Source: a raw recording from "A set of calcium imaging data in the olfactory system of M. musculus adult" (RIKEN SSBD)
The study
In vivo two-photon GCaMP imaging of the adult mouse olfactory system, comparing activity during nasal airflow and during odors at several dilutions.

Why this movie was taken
It is one trial of a concentration series with butyric acid and 'Hex' (hexanoic acid or hexanal); here 'Hex' 1:8100, name and dilution inferred from the file label. The mouse is living and tracheotomized, with artificial sniffing, one cycle per 0.6 s (inferred). GCaMP3 is in mitral/tufted cells of the olfactory bulb; that these are dendrites in glomeruli is inferred. Both panels show the same 497 x 24 µm strip. Top: fluorescence, gray, lightly smoothed. Bottom: dF/F against the mean of 48-53 s, blurred 4 µm: black no change, red +30%, yellow +80%, white +150% or more, blue -25%, cyan -50%. 208 frames, 0.106 s apart, each the mean of 3 scans, from 48.0 to 69.8 s of a 73 s recording. Stimulus times are not recorded; odor onset near 55 s is inferred from other trials, offset unknown. No motion or bleaching correction; detector offset not subtracted.

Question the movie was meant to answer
Does fluorescence change around the odor at this dilution, where along the strip, when and in which direction, and does it follow the sniff cycle?

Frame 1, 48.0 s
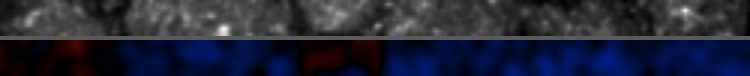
Mitral and tufted cells, the output neurons of the olfactory bulb, send apical dendritic tufts into glomeruli, where axons of sensory neurons sharing one odorant receptor release glutamate onto them. Periglomerular and short-axon cells can inhibit both sides of that synapse. GCaMP3 in the mitral/tufted cells reports calcium entering as the tufts depolarize and fire, smoothed over a few hundred milliseconds by the indicator. The textured domains, tens of micrometres or more across and parted by dim gaps, are probably the tufts of neighbouring glomeruli; the gaps would hold unlabelled periglomerular cells or vessels.

In other work, airflow alone can drive sensory neurons mechanically, so each artificial sniff may pace these tufts before any odor arrives. The trial asks whether dilute "Hex" adds excitation, suppresses activity or alters that rhythm, and in which glomeruli.

The tufts are now in their pre-odor state, probably under airflow. Calcium sits slightly below its baseline mean in most domains, but slightly above it in one compact domain near the middle and in part of the domain at one end. Neighbouring glomeruli may therefore be at different sniff phases or fluctuating independently, though one frame cannot separate either from noise or slight tissue movement.

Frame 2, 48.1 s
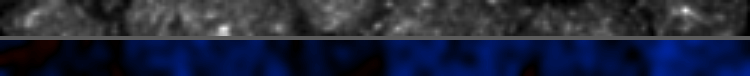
The tufts sit a little lower in calcium than a tenth of a second ago, and this is still pre-odor fluctuation rather than a response. The compact middle domain, slightly above its mean before, has fallen back to about baseline. The raised patch in the end domain has shrunk to a faint remnant, and the domain at the opposite end has dipped further, though by less than about 25%.

If airflow paces these glomeruli, they may be between bursts of sensory input, with calcium being pumped out and GCaMP3 releasing it. A sixth of a sniff cycle is too short to show a rhythm, however, and photon noise could produce changes this small. The middle domain's earlier rise lasted no more than this one step in view, so it is weak evidence that this glomerulus runs at a different sniff phase. Repetition every 0.6 s would be the test.

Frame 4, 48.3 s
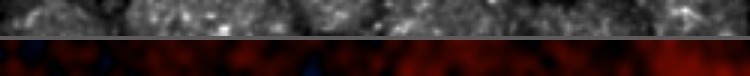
Mitral and tufted tufts across most of the strip gain calcium together, probably in a burst of sensory input during one artificial sniff. In about 0.2 s they pass from below their baseline mean, through roughly baseline, to modestly above it. The end domain that had dipped furthest now rises furthest, though still well under +30%, while the opposite end domain changes little. Sensory axons releasing glutamate would depolarize the tufts and open calcium channels, and GCaMP3 can report a rise at about this speed.

Such a broad, coherent swing makes independent photon noise, which I allowed earlier, an unlikely explanation. A small shift in focus could still raise many glomeruli at once. The compact middle domain dips one step after its neighbours and only returns to about baseline, weakly supporting a later phase there. The rise precedes the inferred odor onset by almost 7 s, so it is probably ongoing activity; only a repeat near 0.6 s would tie it to airflow.

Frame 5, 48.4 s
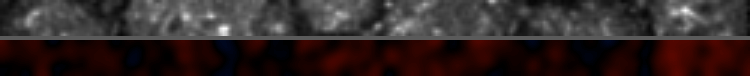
The tufts no longer rise together. The end domain that led the last rise holds its calcium modestly above its mean, while its immediate neighbour slips back to about baseline and the dim gap between them drops slightly below it. The opposite end domain, nearly unmoved a tenth of a second ago, is now faintly raised, and the compact middle domain has climbed from its small dip as the large domain beside it partly falls.

If a sniff drove the earlier rise, these glomeruli may be peaking and recovering at different times, as sensory input and local inhibition differ among them. In other work, glomeruli do follow sniffing at different phases. The middle domain's late rise fits that idea weakly, since each change is close to frame-to-frame flicker. The drop in the gap is poor evidence of inhibition: few photons there make dF/F noisy, and a slight shift of the glomerular edge would look the same.

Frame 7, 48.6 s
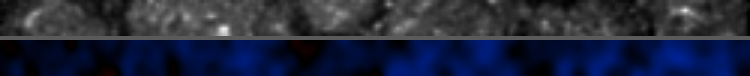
The tufts lose calcium signal almost together, ending the coherent rise. In about 0.2 s most domains pass from modestly above their mean, through roughly baseline, to below it by less than 10%. The end domain that rose most also falls among the furthest. The compact middle domain keeps raised patches one step longer and then dips less than its neighbours, a second hint of a slightly later phase there.

The last broad low was about half a second ago, so one low-high-low swing roughly fits the 0.6 s sniff cycle: sensory glutamate release would pause, and pumps would clear calcium, perhaps helped by periglomerular inhibition. But one cycle is not a rhythm. The fall is brisk for GCaMP3, though not impossibly so: in beating heart cells its fluorescence decays in about 0.2 s (PMC4630588). A focus shift from the animal's own tracheal breathing or pulse therefore stays an alternative, but the speed of the fall is not strong evidence for it.

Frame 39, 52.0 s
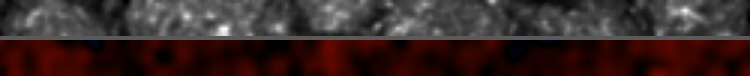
The tufts are still in their pre-odor state, swinging around the same mean with no lasting gain or loss of calcium signal in any glomerulus. Across the 3.4 s since the last note, lows and highs recur every 0.6 s, largest at the end of the strip that rises most strongly (about ±10%) and smaller elsewhere. So regular a beat in every glomerulus supports pacing, probably airflow-driven bursts of sensory glutamate release. Most domains are now near a crest.

The large domain beside the compact middle one also fired once on its own: near 49.0 s it reached about +12% and stayed raised for about 0.3 s while its neighbours fell. Spontaneous activity in one glomerulus can therefore ride on the shared beat.

The compact middle domain and the end domain beyond the large one crest about 0.06 s after the strongest end domain on average. This is less than one frame, but repeated over many cycles it supports the later phase suggested earlier. Bright dendritic processes dim and brighten in place, which argues against sideways movement, and the offset between glomeruli is hard to produce by one shared focus shift.

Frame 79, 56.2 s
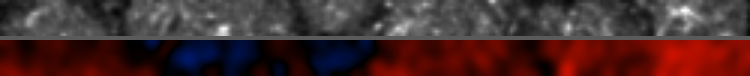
The glomeruli have stopped behaving alike, within about half a second of the inferred odor onset, so their output tufts are probably responding to "Hex" with opposite signs. The end domain that swung most departs first, with a crest of about +18% at 55.5 s. It falls to about baseline between bursts, then climbs to about +26%, past +30% in its core, within 0.2 s. Dilute odor probably adds to sensory glutamate release there at each sniff. Several other domains now begin to swing above their mean, reaching about +8 to +13%, and crest about 0.1 s after it.

The large domain and the compact middle one drop below their mean from about 55.2 s and stay there, mostly 3–10% down, keeping only a weak sniff ripple. This could reflect inhibition by periglomerular or short-axon cells, or reduced airflow-driven sensory input; the movie cannot separate these. In other work, suppressed mitral/tufted calcium mostly came with reduced glutamate input to the same glomerulus (PMC8059884), which favours the second.

A focus shift shared by all glomeruli now explains little. Fine processes in both dimmed domains keep their pattern, so local drift in depth is also an unlikely cause of their loss.

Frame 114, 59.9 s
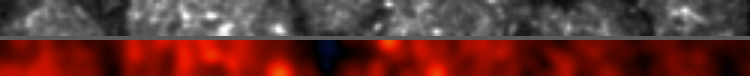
The odor-period excitation has spread from glomerulus to glomerulus. The domain just across the middle one joined the far end about a second after it, cresting at about +32% near 57.4 and 58.0 s and staying above +10% between most sniffs, so repeated glutamate release probably outpaced calcium clearance and GCaMP3 decay. It is now weaker, cresting near +22%. The large domain, below its mean at 56.2 s, reached baseline by about 57.5 s, climbed from about 59 s and now crests near +26%, past +30% in places; its suppression was transient. The end domain beyond it has also built up, to about +20%.

The compact middle domain was held a few percent below its mean for about 4 s and has only now recovered to about baseline, consistent with local inhibition or weakened sensory drive that is fading.

The far end still returns to about baseline each cycle, so its gain stays phasic. It has kept its sniff phase, but the other domains now crest about 0.1 s after it; before odor, the large domain and the tufts across the middle crested with it. Odor has probably shifted sniff timing in these glomeruli.

Several small bright spots stay raised throughout the cycle. They are probably cell bodies or thick dendrites with slower calcium clearance, since they brightened along with their surroundings without moving.

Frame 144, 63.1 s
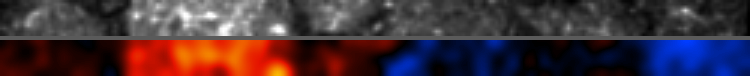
Activity has switched sides. Near 61.6–62.2 s, within about two sniffs, the far end loses its raised calcium and falls below its mean, the large domain steps up to about +40%, and the compact middle domain, at baseline until then, rises to crest above +20%. Such a coordinated reversal suggests the odor drive itself changed, perhaps at odor offset, which is not recorded.

The large domain now holds about +30% or more through a whole cycle, with cores above +50%. Its gain stops sharply at its borders and its dendrites stay in place, so this is probably sustained drive onto one glomerulus's tufts. The end domain beyond it peaked earlier, near +31% at 61.6 s, and is subsiding.

Tufts just across the middle domain have lost their gain and dip to about −9%, and the far end sits below its mean, reaching about −16% overall and nearly −25% in places, though it still swings with each sniff. Lateral inhibition by periglomerular or short-axon cells could do this, as could adapted or withdrawn sensory input.

Sniff-scale swings persist almost everywhere, but the large domain's crests (62.1, 62.5 and 63.1 s) are unevenly spaced and out of step with its neighbours, so its plateau is only loosely tied to the sniff.

The middle domain now stays above its mean throughout the cycle, by about 4–20%, so its earlier lowering has been replaced by excitation.

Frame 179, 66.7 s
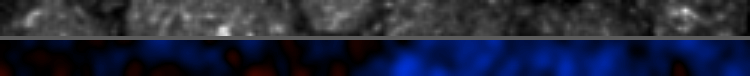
The sustained excitation in the large glomerulus has ended, probably because odor-driven glutamate release stopped or adapted and pumps cleared the calcium. Its tufts, which held above about +30% at 63.1 s, now hover around their baseline mean through a whole cycle, with barely any sniff-scale swing. Its dendrites remain in place while one bright spot at its edge has dimmed with it, so that spot's earlier gain was probably calcium rather than drift into focus.

The compact middle domain and the end domain beyond the large one still swing from about baseline to modestly above it, probably under airflow.

Tufts immediately across the middle domain stay below their mean throughout, while the far end domain now regains about baseline at its crest. This low state outlasts the large glomerulus's response, which weakens my idea of lateral inhibition driven directly by it. Slow inhibition, post-odor loss of sensory drive or local depth drift remain possible; uniform bleaching fits poorly, since the other half returned to baseline.

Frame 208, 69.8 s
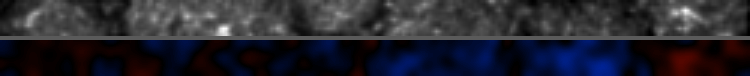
The bulb has largely returned to sniff-scale pacing, with no glomerulus holding raised calcium throughout the cycle. The far end domain, which only regained baseline at its crest at 66.7 s, now reaches about +8%, dips to about −11% within 0.3 s, then rises above its mean again about half a second after that crest. Its swing is about as large as before odor. What has recovered is mainly its baseline, since the sniff rhythm never stopped there; airflow probably drives it throughout.

The end domain beyond the large glomerulus crests about 0.1 s later, at about +10%, and takes 0.2–0.3 s to decay. A fall of that length is reasonable for GCaMP3, and the delay between the two ends argues against one shared focus shift. The large glomerulus again swings modestly around its mean, so its weak rhythm at 66.7 s was temporary.

Tufts across the middle domain remain below their mean, between about −4% and −13%, although the dip shallows as their neighbours crest. They probably still receive sniff-paced drive on a lowered baseline; slow inhibition or reduced sensory input could explain it. Local depth drift is less likely, because their fine structure still resembles its pre-odor pattern. One trial cannot establish that the odor caused it.

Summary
Sensory axons release glutamate onto mitral/tufted tufts in glomeruli, local interneurons can restrain both, and GCaMP3 reports the resulting calcium. Before 55 s every domain swings around its mean every 0.6 s, most strongly at the far end (about ±10%), consistent with airflow-paced input.

From about 55.2 s the glomeruli diverge. The far end crests at +18% by 55.5 s and about +26% from 56.1 s, falling to near baseline between sniffs. The domain across the middle follows, peaking at about +32% at 57.4–58 s. The large and middle domains instead drop by up to 10%; the large one recovers by about 57.5 s, the middle one only by about 59.5 s. The large domain climbs from about 59 s. Near 62 s activity switches sides: the far end falls below its mean, the large domain steps to about +40%, and the middle domain crests above +20%. The large domain returns to baseline by about 65.5 s. By 69.8 s the far end swings around its mean again, but tufts across the middle domain stay about 4–13% low.

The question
Mostly answered. Fluorescence changes around the inferred odor period in both directions: up first at the far end and across the middle (55.4–62 s), down first in the large and middle domains (from 55.2 s), with signs roughly exchanged after about 62 s. All domains carry the 0.6 s rhythm before, during and after; it is loosest on the large domain's plateau.

Airflow and valve times are not recorded, so locking to the sniff itself is inferred from the period. Trials of the same strip at "Hex" 1:2700 and 1:100 repeat this sequence with similar timing and size, which makes chance activity or depth drift unlikely but shows little dependence on the labelled dilution. No blank trial was checked, so responses to valve or flow changes are not excluded.

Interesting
1. The large domain dips, then is excited in two stages, from about 59 s and at about 62 s. The first probably falls within the odor. The second may follow odor offset: in a butyric acid trial the middle domain's strong response ends near 61 s and the large domain rises then too. Glutamate input to mitral/tufted cells can build slowly or outlast an odor (PMC8059884). Recorded valve times, varied odor durations and blank trials would test this.

2. Signs exchange: tufts excited early are lowered later, and the middle domain, lowered early, is excited later. With butyric acid the domain across the middle is lowered first and raised after about 61 s. Adaptation and recovery of sensory drive, or shifting inhibition, could explain it; confidence in a neural cause is moderate to high. Glutamate imaging, and GABA-B or dopamine receptor blockers, would separate these.

3. Sniff timing shifts. Before odor, the large domain and the tufts across the middle crest with the far end, while the middle and opposite end domains lag by about 0.06 s; during odor, all lag the far end by about 0.1 s. Odor may delay input or peak calcium in these glomeruli; slower decay on a raised baseline could also contribute. Confidence is moderate, given the 0.1 s frames. Averaging unmerged scans by recorded sniff phase, with sensory-axon imaging, would test it.

